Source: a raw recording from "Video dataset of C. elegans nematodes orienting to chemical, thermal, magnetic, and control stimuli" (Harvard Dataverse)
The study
Groups of wild-type C. elegans are filmed on agar in chemical, thermal or magnetic conditions or matching controls, to compare their behaviour.

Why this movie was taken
It is one of several thermal assays, made for tracking worm positions. Nominally 20-30 N2 day-1 adults, raised at 25 C, were placed in a droplet at the centre of a 10 cm agar square, at about 23 C in a 0.5 C/cm gradient (20 to 25 C edge to edge), present throughout. The gradient's direction in the image is unknown. Worms can crawl away only once the droplet is absorbed; that time is not recorded. Single greyscale USB-microscope view, no fluorescent marker; worms are small bright curves. Only the central ~36 mm is seen, roughly 56 µm/pixel (inferred). 360 frames, 5 s apart, 0 to 29 min 55 s (inferred; no timestamps). Undulations are not resolved; worms merge when clumped and may leave or re-enter view. Processing subtracts a blurred copy of each frame and dims static background by 70%, also dimming worms that stay put for nearly the whole movie and leaving dark halos around clumps.

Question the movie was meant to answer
How do worms move and distribute over time from the release point in a linear thermal gradient?

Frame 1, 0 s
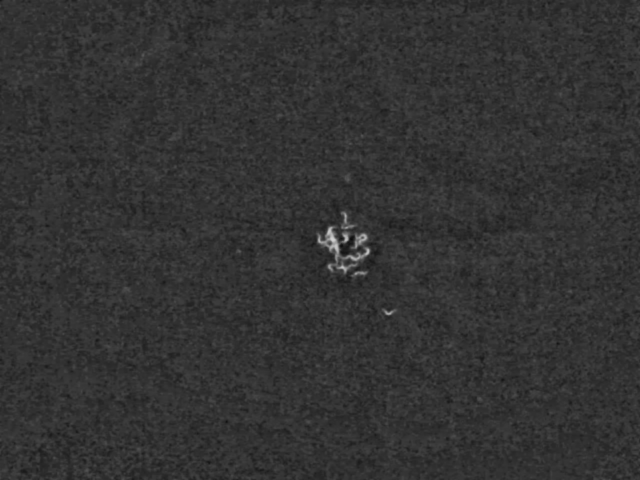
These are adult *C. elegans*, each a roughly 1 mm animal that crawls on its side by passing dorsoventral muscle bends along its body. In other work, the AFD sensory neurons detect temperature changes as small as hundredths of a degree and compare them with a memory of the cultivation temperature. Through interneurons such as AIY, they bias when a crawling worm reverses or turns and which way it then heads, so thermotaxis is a biased search rather than a straight march. These worms were raised at 25 °C and start near 23 °C, so a remembered preference would pull them toward warmth, although in other assays warm-seeking is weaker and more condition-dependent than cold-seeking. Starvation, local search and crowding could also shape their spread.

At the start the population is still concentrated at the release point. Around fifteen bodies can be made out, but overlaps prevent a true count. They lie in a loose patch 3–4 mm wide, spanning under 0.2 °C, so all sense nearly the same temperature. Their bent and looped postures fit swimming or turning, but one frame cannot tell which, nor whether liquid still holds them. One worm already lies about 4 mm from the patch centre; it either crawled out early or was deposited there.

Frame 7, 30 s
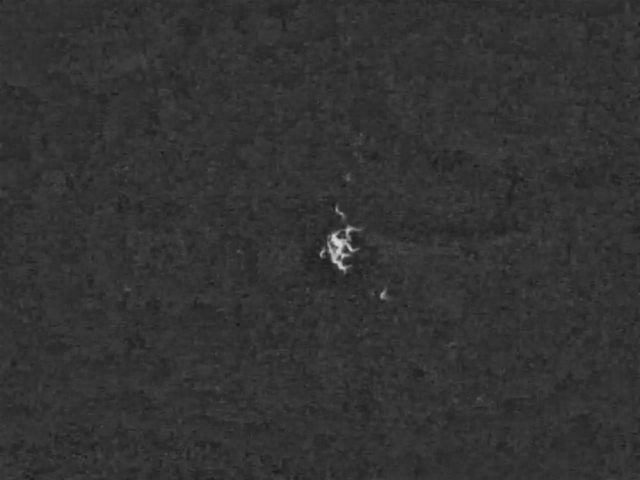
The worms draw together rather than disperse: within about 10 s the loose patch tightens, and by 30 s most bodies overlap in a clump about 2 by 2.5 mm. Surface tension in a shrinking droplet probably gathers them, although collisions and entanglement could do the same. Social feeding is a weaker explanation, because N2 carries the npr-1 allele that makes worms largely solitary.

At least one worm appears to break free by 10 s, moves along the clump's edge and is back in contact with it by 20 s, so whatever liquid remains does not hold every animal. Another is just separating at the opposite edge from the outlier.

The outlying worm travels under its own power, at times above 0.2 mm/s. It curls tightly at 25 s, then heads back the other way, which fits a sharp omega-like turn, though a reversal is possible. These are reorientations that thermosensory circuits can bias, but no shared direction is evident yet.

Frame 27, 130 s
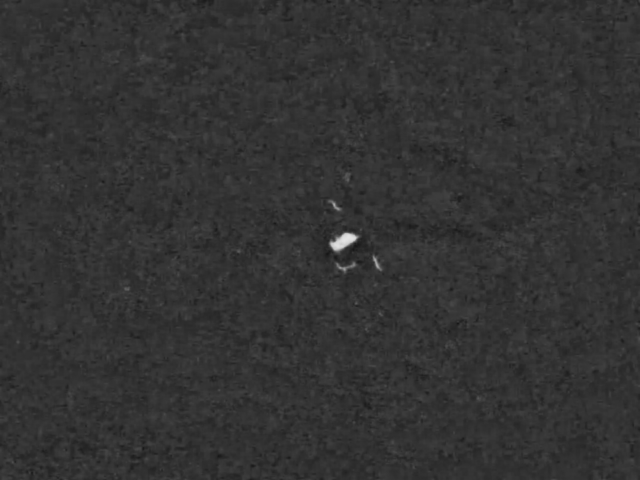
Most of the population is still held together rather than searching the gradient. The worms pack from an open tangle into a near-solid mass by about 80 s, and by 130 s they form a block about 1.7 by 0.8 mm. A shrinking water film remains the likeliest cause, because capillary forces can press worms side by side, as they do for pairs in thin films in other work. The changing outline suggests the bodies still move or are being rearranged, but individual undulations are hidden.

The earlier outlier is no longer separate by 45 s; it had turned back and probably rejoined the clump. The worm that separated on the opposite side stays within about 1 mm of its place for 100 s while changing posture, so it is either turning locally or stuck in residual liquid. One or two bodies linger just outside the clump. By 130 s a straighter worm lies about 2 mm away, perhaps beginning to crawl out. The clump spans under 0.1 °C, and no shared direction is evident.

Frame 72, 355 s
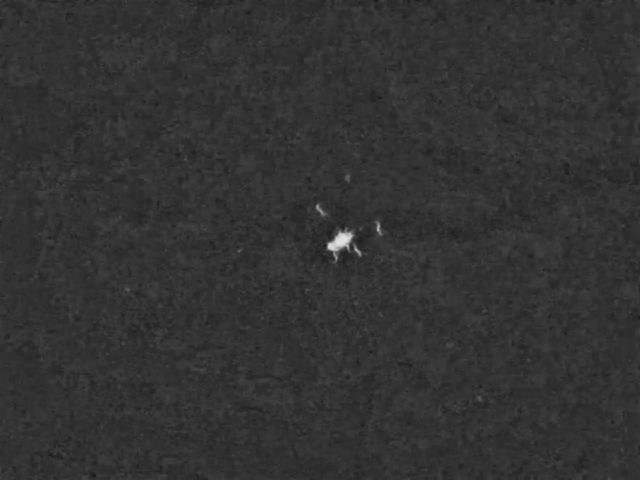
The water film holding the worms is probably thinning, because the packed block gives way to a ragged cluster. Loops of body show along its edge by 170–205 s, and after a compact moment at 240 s, body ends project on several sides from about 255 s onward. Those worms seem partly free but still held or entangled at the other end, so their own muscle bending probably now competes with the capillary forces. Active pushing without drying could look similar.

Leaving is still reversible. The straight worm reaches nearly 4 mm from the clump at about 160 s, but by 170 s it is already closing in. A worm, probably the same one, then arcs around the clump 2–3 mm out and is beside it by about 225–240 s, so that departure did not become dispersal. The long-separated worm keeps changing posture about 2 mm out and ranges over only about 1 mm. From about 345 s another worm is free on a different side. Exits share no direction, so release and local turning, rather than thermotaxis, still seem to set the distribution.

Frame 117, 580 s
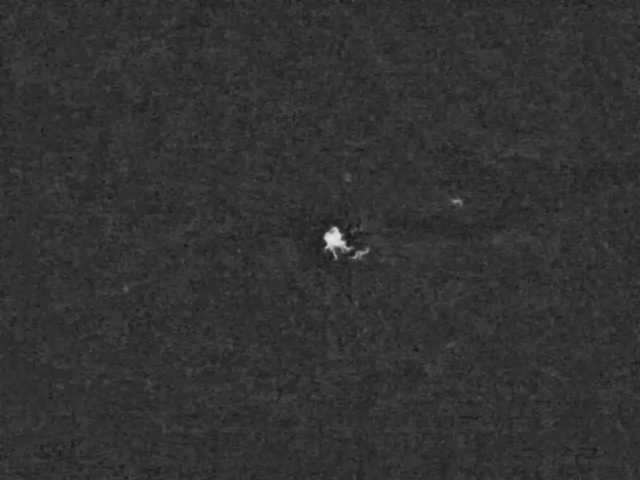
Dispersal first reverses and then produces its first sustained departure. Both free worms crawl in during 360–385 s and meet the clump's edge, and by 390 s neither is separate. The cluster draws in from splayed bodies to a compact ball by 435–460 s, with one body trailing, and is open again by 540 s. This repacking weakens a reading of steady release by a thinning film; residual liquid, entanglement and turns that bring worms back could all contribute.

One worm leaves the clump at about 485 s and runs outward at roughly 0.25 mm/s, a brisk crawl, to about 9.5 mm by 525–530 s. There it curls tightly, as in an omega-like turn, and crawls back in to about 6 mm by 550 s. It then makes a short outward move, turns again and curves around the origin, ending about 7 mm out at 580 s. The whole trip spans at most about 0.5 °C. These reorientations could be thermosensory, since the worm turned back after a large temperature change, or spontaneous search; one path cannot distinguish them. At 580 s one or two more bodies stretch from the clump's edge, but most worms remain held.

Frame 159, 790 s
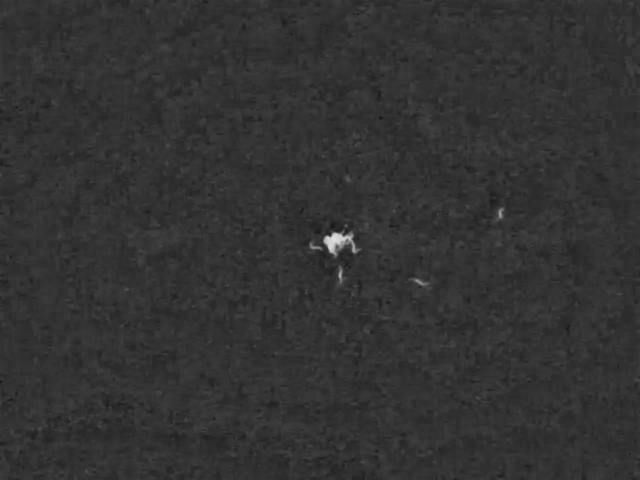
Escape from the clump is speeding up, probably because the liquid and tangled bodies hold the worms less firmly. A second worm is already free 1.5–2.5 mm out at 590–605 s, but it is soon back near the clump. Otherwise body ends project while most worms stay packed, until about 695 s, when several bodies lie clear together. By 740 s one of them is nearly 4 mm out, and by 755 s others lie separately around a cluster with open gaps. At 790 s two worms are about 5 and 9 mm out, a third is about 2 mm out on another side, and a fourth is barely detached.

The first wanderer looks like a searching animal rather than one marching along the gradient. It loops back from about 7 mm to below 4 mm by 600 s, turns about 4–5 mm out, then crawls out on a new heading to about 9 mm by 680 s. It moves at 0.2–0.3 mm/s within runs, but turns keep its net progress below 0.1 mm/s. It works back and forth 7–8 mm out until about 725 s, then curves around the origin and heads out again, and is the farthest worm at 790 s.

Both distant worms lie on one side of the release point, a first hint of bias, but two animals and an unknown gradient direction cannot separate thermotaxis from chance.

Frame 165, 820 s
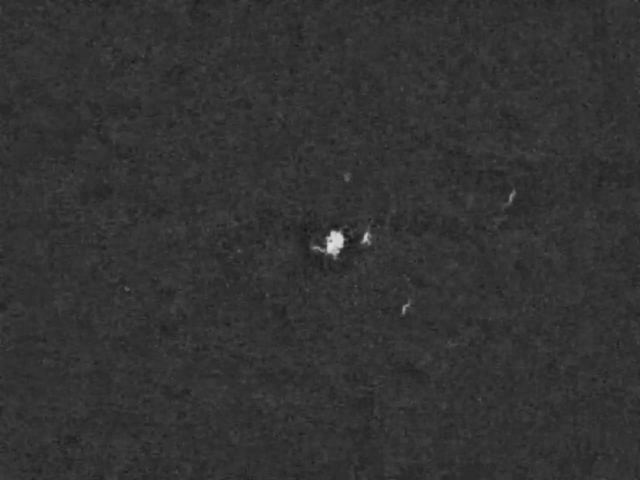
Small groups as well as single worms now leave the cluster, so contact between animals still shapes the exits. The worm that was 2 mm out is back at the cluster's edge by 795 s. By 805 s two bodies lie free together about 1.5–2 mm away; one is probably that worm. They stay overlapped through 820 s while changing posture, perhaps held by a shared water film, though repeated collision is possible. The remaining cluster is compact, and a worm on the opposite side curls and straightens without getting clear.

The two distant worms crawl at up to roughly 0.2–0.3 mm/s but spend much of this motion reorienting. The farthest makes a loop about 1–2 mm across, slows, then heads out to about 10 mm. The other goes from about 5 to 6.5 mm, hooks its body by 815 s and doubles back, suggesting a sharp turn or reversal. Their headings diverge, which favours individual search over a shared thermal course, although thermosensory bias could still emerge over longer paths.

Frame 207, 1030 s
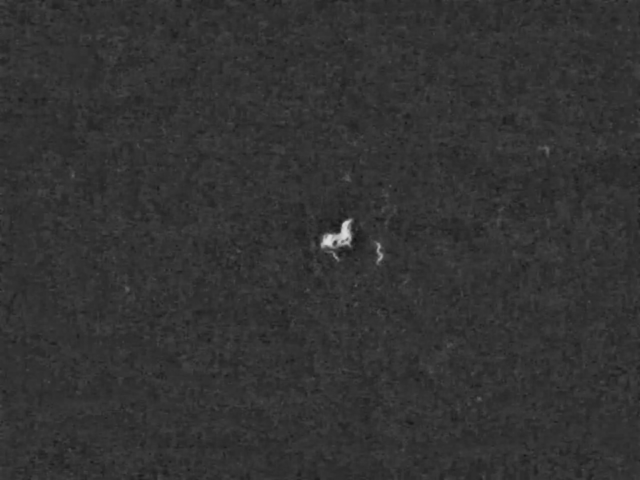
Worms now escape readily but rarely travel far, so release from the clump and lasting dispersal look like separate steps. By 890–925 s several bodies lie clear within about 2–4 mm, mostly on the outward wanderers' side. Some meet and overlap again by 925–960 s. By 1015 s two worms lie free near each other about 2 mm out. They touch by 1025 s, and at 1030 s they form one S-shaped pair, while another body lies just off the clump's edge. Free worms therefore still meet and stay in contact, through crossing paths or shared residual liquid; others have probably rejoined. The cluster itself opens into two lobes with gaps.

The inner wanderer reaches about 7.5 mm by 840 s, lingers near 7 mm, then crawls back to below 3 mm by 895 s and merges with bodies beside the cluster. The other works back and forth near 10 mm, runs on to about 13 mm by 905 s, up to 0.65 °C from the start, and then stops. It shifts by less than about 0.5 mm until 950 s and barely moves afterwards while its outline changes slightly, suggesting a pause or local turning. One sustained outward traveller and one returner weaken the earlier hint of bias; thermotaxis remains untested.

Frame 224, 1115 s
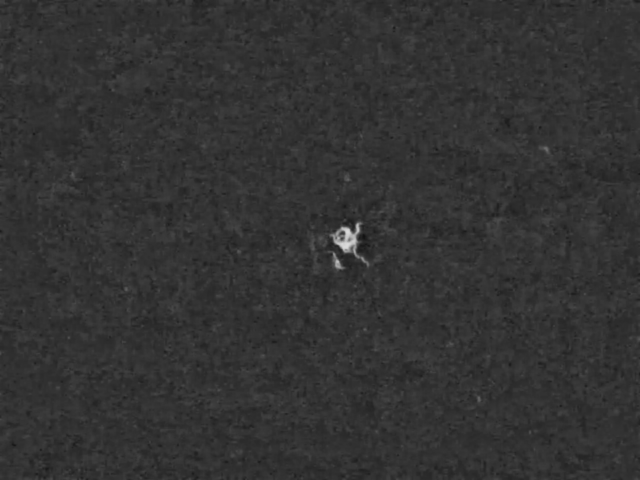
The worms near the cluster make short outings that mostly end where they began, so escape is now common but net dispersal has almost stopped. Single bodies appear about 1.5–3 mm out on several sides of the cluster, yet by 1115 s none is that far out, and worms are only at or near its edge. A worm almost 3 mm out at 1085 s is gone 15 s later, a return that needs only ordinary crawling speed, although identities cannot be followed with certainty.

Because free worms return, film forces alone cannot explain the clustering. Frequent turning, as in the local search worms make after losing food, is likely; attraction to moisture or to other worms is possible. These outings span at most about 0.15 °C and share no direction.

One body just off the edge barely relocates throughout, while the cluster opens into a ring with two bodies stretching outward. The 12–13 mm wanderer still hardly moves, now for over 150 s, so a long pause or quiescence fits better than active turning.

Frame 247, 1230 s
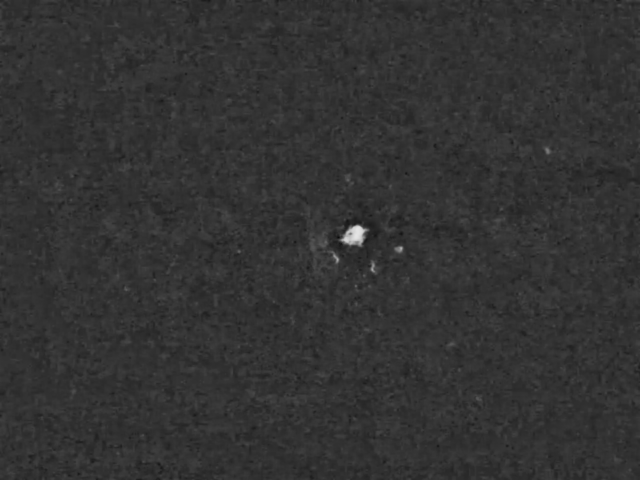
The worms still cycle between leaving and rejoining the aggregate, with little lasting dispersal. Exits peak near 1190 s, when about six bodies lie clear on several sides. By 1230 s only three remain near the clump, and most others have probably merged back into a compact mass about 1.4 mm across. One worm 3 mm out at 1135 s is gone by 1155 s, a return possible at ordinary crawling speed. The mass also shifts about 0.5 mm as it reforms, so it is probably rebuilt by moving, touching animals rather than just pinned by residual liquid, though shared moisture may still help.

From 1170 s, one or two worms hover 2–3 mm out on one side. One appears compact at 1230 s, perhaps curled in a turn. This fits local search, and 3 mm spans at most 0.15 °C.

The body beside the clump and the worm 12 mm out still hardly move, the latter for about 270 s. Prolonged inactivity is likely, but its cause is unknown; neither shows active tracking of the gradient.

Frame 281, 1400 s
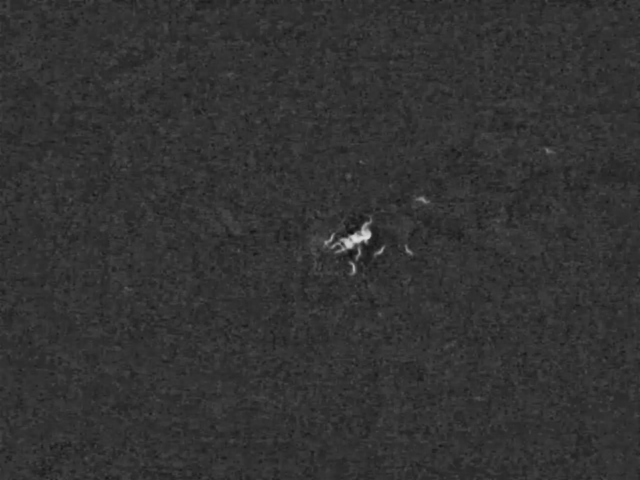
The aggregate goes through another cycle of release and recapture, then loosens again. By 1260 s four worms lie near one another 1.5–3 mm out on one side and another is about 2 mm out elsewhere. Three of the group touch at 1285 s, but by 1315 s most have probably rejoined, with bodies trailing from the clump. This supports physical contact, and possibly shared moisture, as part of what draws free worms back.

From 1345 s several worms are clear at once, first on several sides. By 1400 s one is about 4.4 mm out, farther than most recent outings, while the clump has opened into a row about 2.5 mm long with projecting bodies. Its members are probably less tightly held.

The farther exits now lie mostly on the early wanderers' side, but 4.4 mm spans at most 0.22 °C and few animals are involved, so thermotaxis remains unproven. The long-stationary body beside the clump is gone from its place by 1400 s, probably having moved. The worm 12 mm out still stays put but looks straighter from 1345 s, hinting at a posture change during prolonged inactivity.

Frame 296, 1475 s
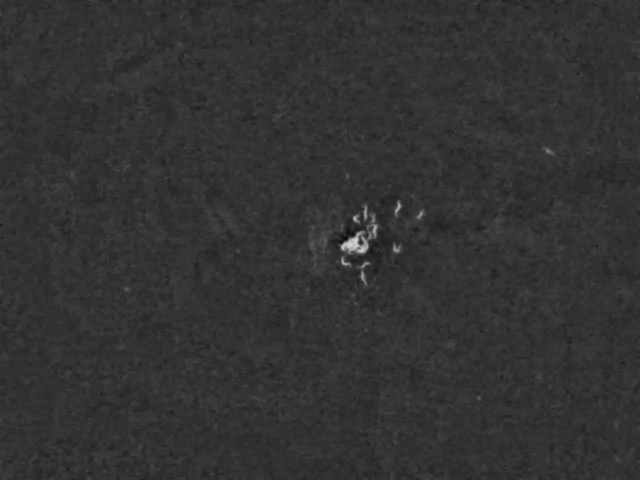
The aggregate goes from shedding single worms to breaking open. By 1440 s it has split into spread arms, and at 1450 s a chain of touching bodies arcs beside it. By 1475 s roughly eight to ten worms lie around a smaller, looped core, the most separated so far. Weaker adhesion from drying and more active crawling could both contribute. The bent and S-shaped bodies fit worms crawling on agar.

Separation still is not travel. The worm 4.4 mm out curls tightly at 1410–1425 s, then a straighter worm, probably the same one, is about 1 mm nearer by 1440–1450 s, consistent with a sharp reorienting turn. Another reaches 3.5 mm on a different side, then probably rejoins the chain by 1450 s.

The three outermost of the group lie 2.4–4 mm out on the early wanderers' side. This repeats the earlier hint of bias, but they span at most about 0.2 °C and could reflect chance or contact. The worm 12 mm out remains inactive after more than 500 s.

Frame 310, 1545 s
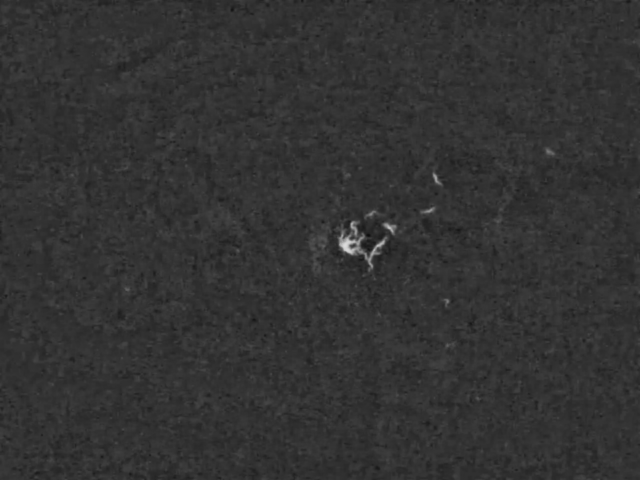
Some worms now turn separation into real travel, while most rejoin the loosened aggregate. One outer worm, 3 mm out at 1475 s, crawls to about 6.6 mm by 1500 s at roughly 0.13–0.18 mm/s. It compacts at 1510 s, probably in a sharp turn, then moves sideways and probably inward to about 5.6 mm. A second turns back slightly, then curves around the origin to about 6 mm on a diverging heading. Another leaves by 1520 s and reaches about 4 mm. These paths look like runs broken by reorientations, which thermosensory neurons could bias but which also occur without a gradient.

The worms on other sides mostly merge again by 1500 s. The core opens into linked chains by 1520 s, then partly regathers, so contact or moisture still retains them.

All three travellers lie on the early wanderers' side, strengthening the hint of bias. Yet two headings differ by about 70°, and the gradient's direction is unknown. The worm 12 mm out stays put.

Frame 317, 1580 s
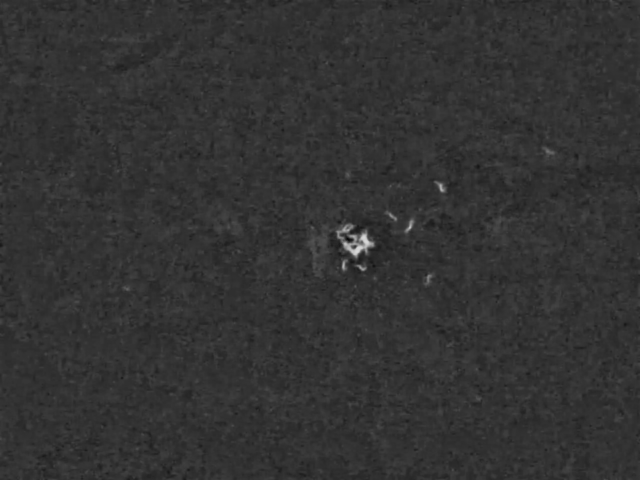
The travellers stop dispersing: two turn back and one lingers, so leaving the aggregate still does not commit a worm to a long run. One crawls from about 4.5 to 3.2 mm out at up to roughly 0.2 mm/s, looks compact at 1575 s, then reverses its direction of travel, consistent with a sharp turn or reversal. Another comes in from about 6 to 4.6 mm. The third bends and straightens near 5.8 mm with little net travel. In other work, worms taken off food shift from local search to longer runs after roughly 15 minutes (PMC4358340), so persistent turning here could reflect attraction to moisture or other worms, though time off food is unknown.

Meanwhile a fourth worm detaches on the same side and reaches about 2.5 mm, while the outstretched arm breaks up and the aggregate regathers to about 2 mm across, leaving two bodies just outside. The inward turns weaken the hint of bias, since the travellers share a side but no sustained heading. The worm 12 mm out stays put.

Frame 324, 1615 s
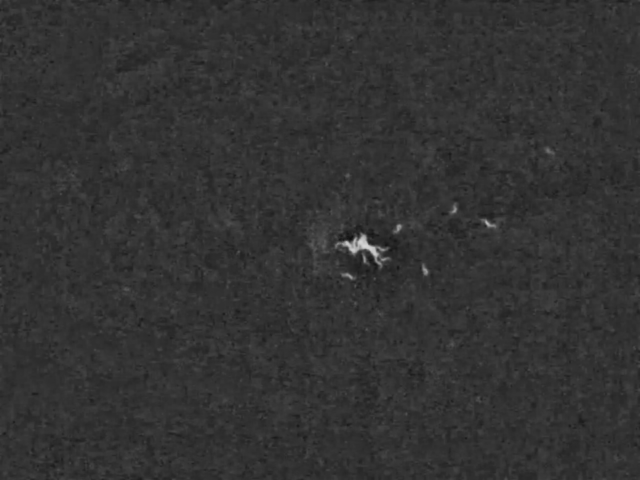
The free worms now combine sharp reorientations with short runs, the normal structure of search on agar. The worm near 5.7 mm shifts back and forth until 1590 s, then curves onto a new heading and runs to about 7.5 mm at roughly 0.2 mm/s. The one that had come inward to 4.6 mm compacts, probably in a tight turn, then crawls across to about 5.8 mm. The one at 3.2 mm probably passes it going the opposite way, curling near 1600 s and ending about 4.1 mm out, although their close paths make a swap of identities possible. The fourth keeps turning near 2.5 mm.

The earlier inward turns were therefore probably reorientations rather than returns, which weakens attraction back to the clump as their cause. All four stay on the same side, but their headings diverge, and 7.5 mm spans at most about 0.38 °C, so thermotaxis is still unproven.

The aggregate recaptures two bodies by about 1590 s, then stretches to 3 mm with several body ends projecting while another worm separates, so its hold remains partial. The worm 12 mm out stays put.

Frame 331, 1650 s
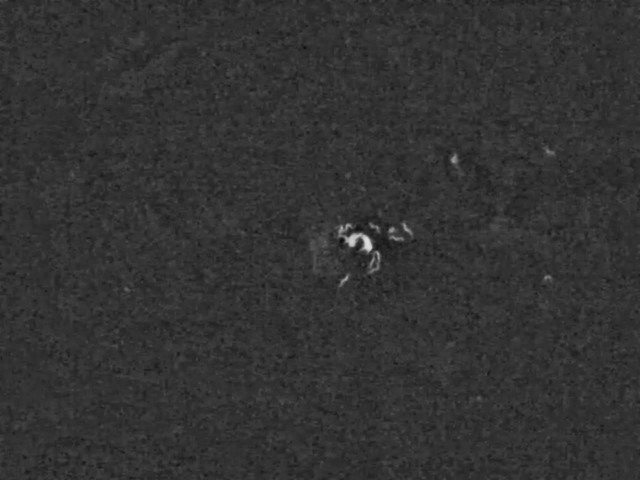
Two travellers make the clearest long runs of this episode, but on strongly divergent headings, so they cannot both be crawling straight up the same gradient. One crawls from about 8 to 10.5 mm out at 0.2–0.24 mm/s until 1630 s, then slows, curls by about 1640 s and stays put near 11 mm. The other runs at about 0.15 mm/s until 1630 s, slows, and is compact near 7.4 mm by 1650 s. These fit runs ending in pauses or turns. Their paths lie roughly 120–130° apart, weakening the hint of bias further, although thermosensory modulation remains possible.

The worm nearly 4.5 mm out veers away until 1625 s, turns back and probably joins others 2–2.7 mm out; the nearer worm keeps turning there. Meanwhile the cluster sheds bodies while its core packs into an arc about 1.4 mm wide. Two worms appear to form a touching loop beside it, so release and retention by contact or moisture occur together. The worm 12 mm out remains inactive.

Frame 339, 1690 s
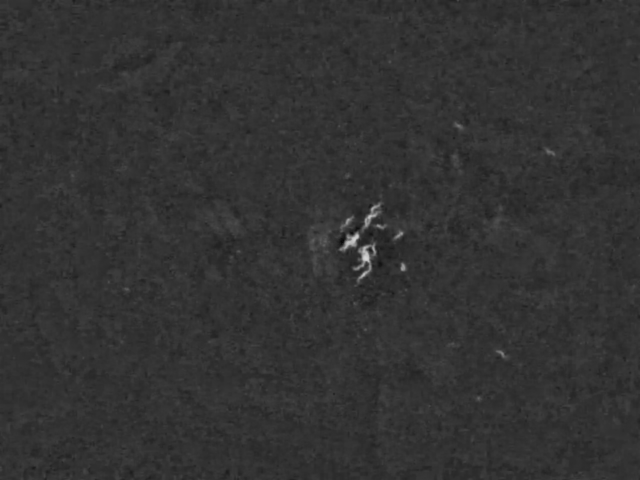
The aggregate takes worms back and then breaks into separate groups, so its hold is now local contact between a few bodies rather than one shared mass. By 1665 s the detached worms 2–2.7 mm out and the one on the opposite side have mostly rejoined. From 1670 s the core divides into two lobes, and by 1690 s two small knots, a chain of overlapping worms and several singles span about 4.5 mm. Continued body bending probably pulls them apart as residual moisture weakens, though neither adhesion nor drying is directly visible.

The farther active traveller ends its pause, crawls inward from about 11 to 8.6 mm at roughly 0.16 mm/s, then turns nearly at right angles and runs back out to about 10 mm. The other leaves its compact posture and reaches about 9.5 mm by 1675 s, then veers sideways and slightly inward. Run-and-turn search explains both paths; thermosensory bias remains possible but unproven. The worm 12 mm out stays inactive.

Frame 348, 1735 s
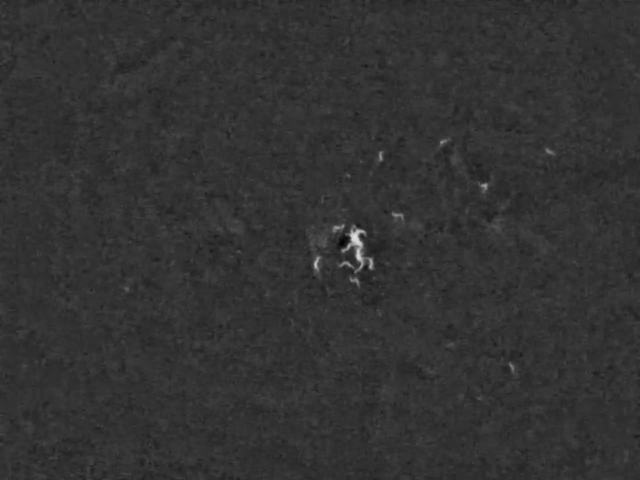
The aggregate now sends out a real traveller while two earlier ones reorient, so exit is becoming longer search for at least some worms. Several worms separate by 1705 s. One makes a nearly straight run from about 3 to 7.5 mm out by 1735 s at 0.16–0.19 mm/s, reorienting little. A companion slows and pauses or turns near 5 mm.

The traveller that had veered inward crawls from about 9 to 7 mm, swings outward, then compacts near 8 mm. The farther active one curls tightly near 11 mm at 1710–1720 s, then uncurls and moves off, as in an omega-like turn or brief curled pause.

A worm on the opposite side arcs around the aggregate about 2.5 mm out, fitting curved local search. Two others probably rejoin it as the core repacks, splits and touches again.

The new exits renew the shared-side bias, but one-sided release could produce it and the nearby inward run weakens a thermal explanation. The worm 12 mm out stays inactive.

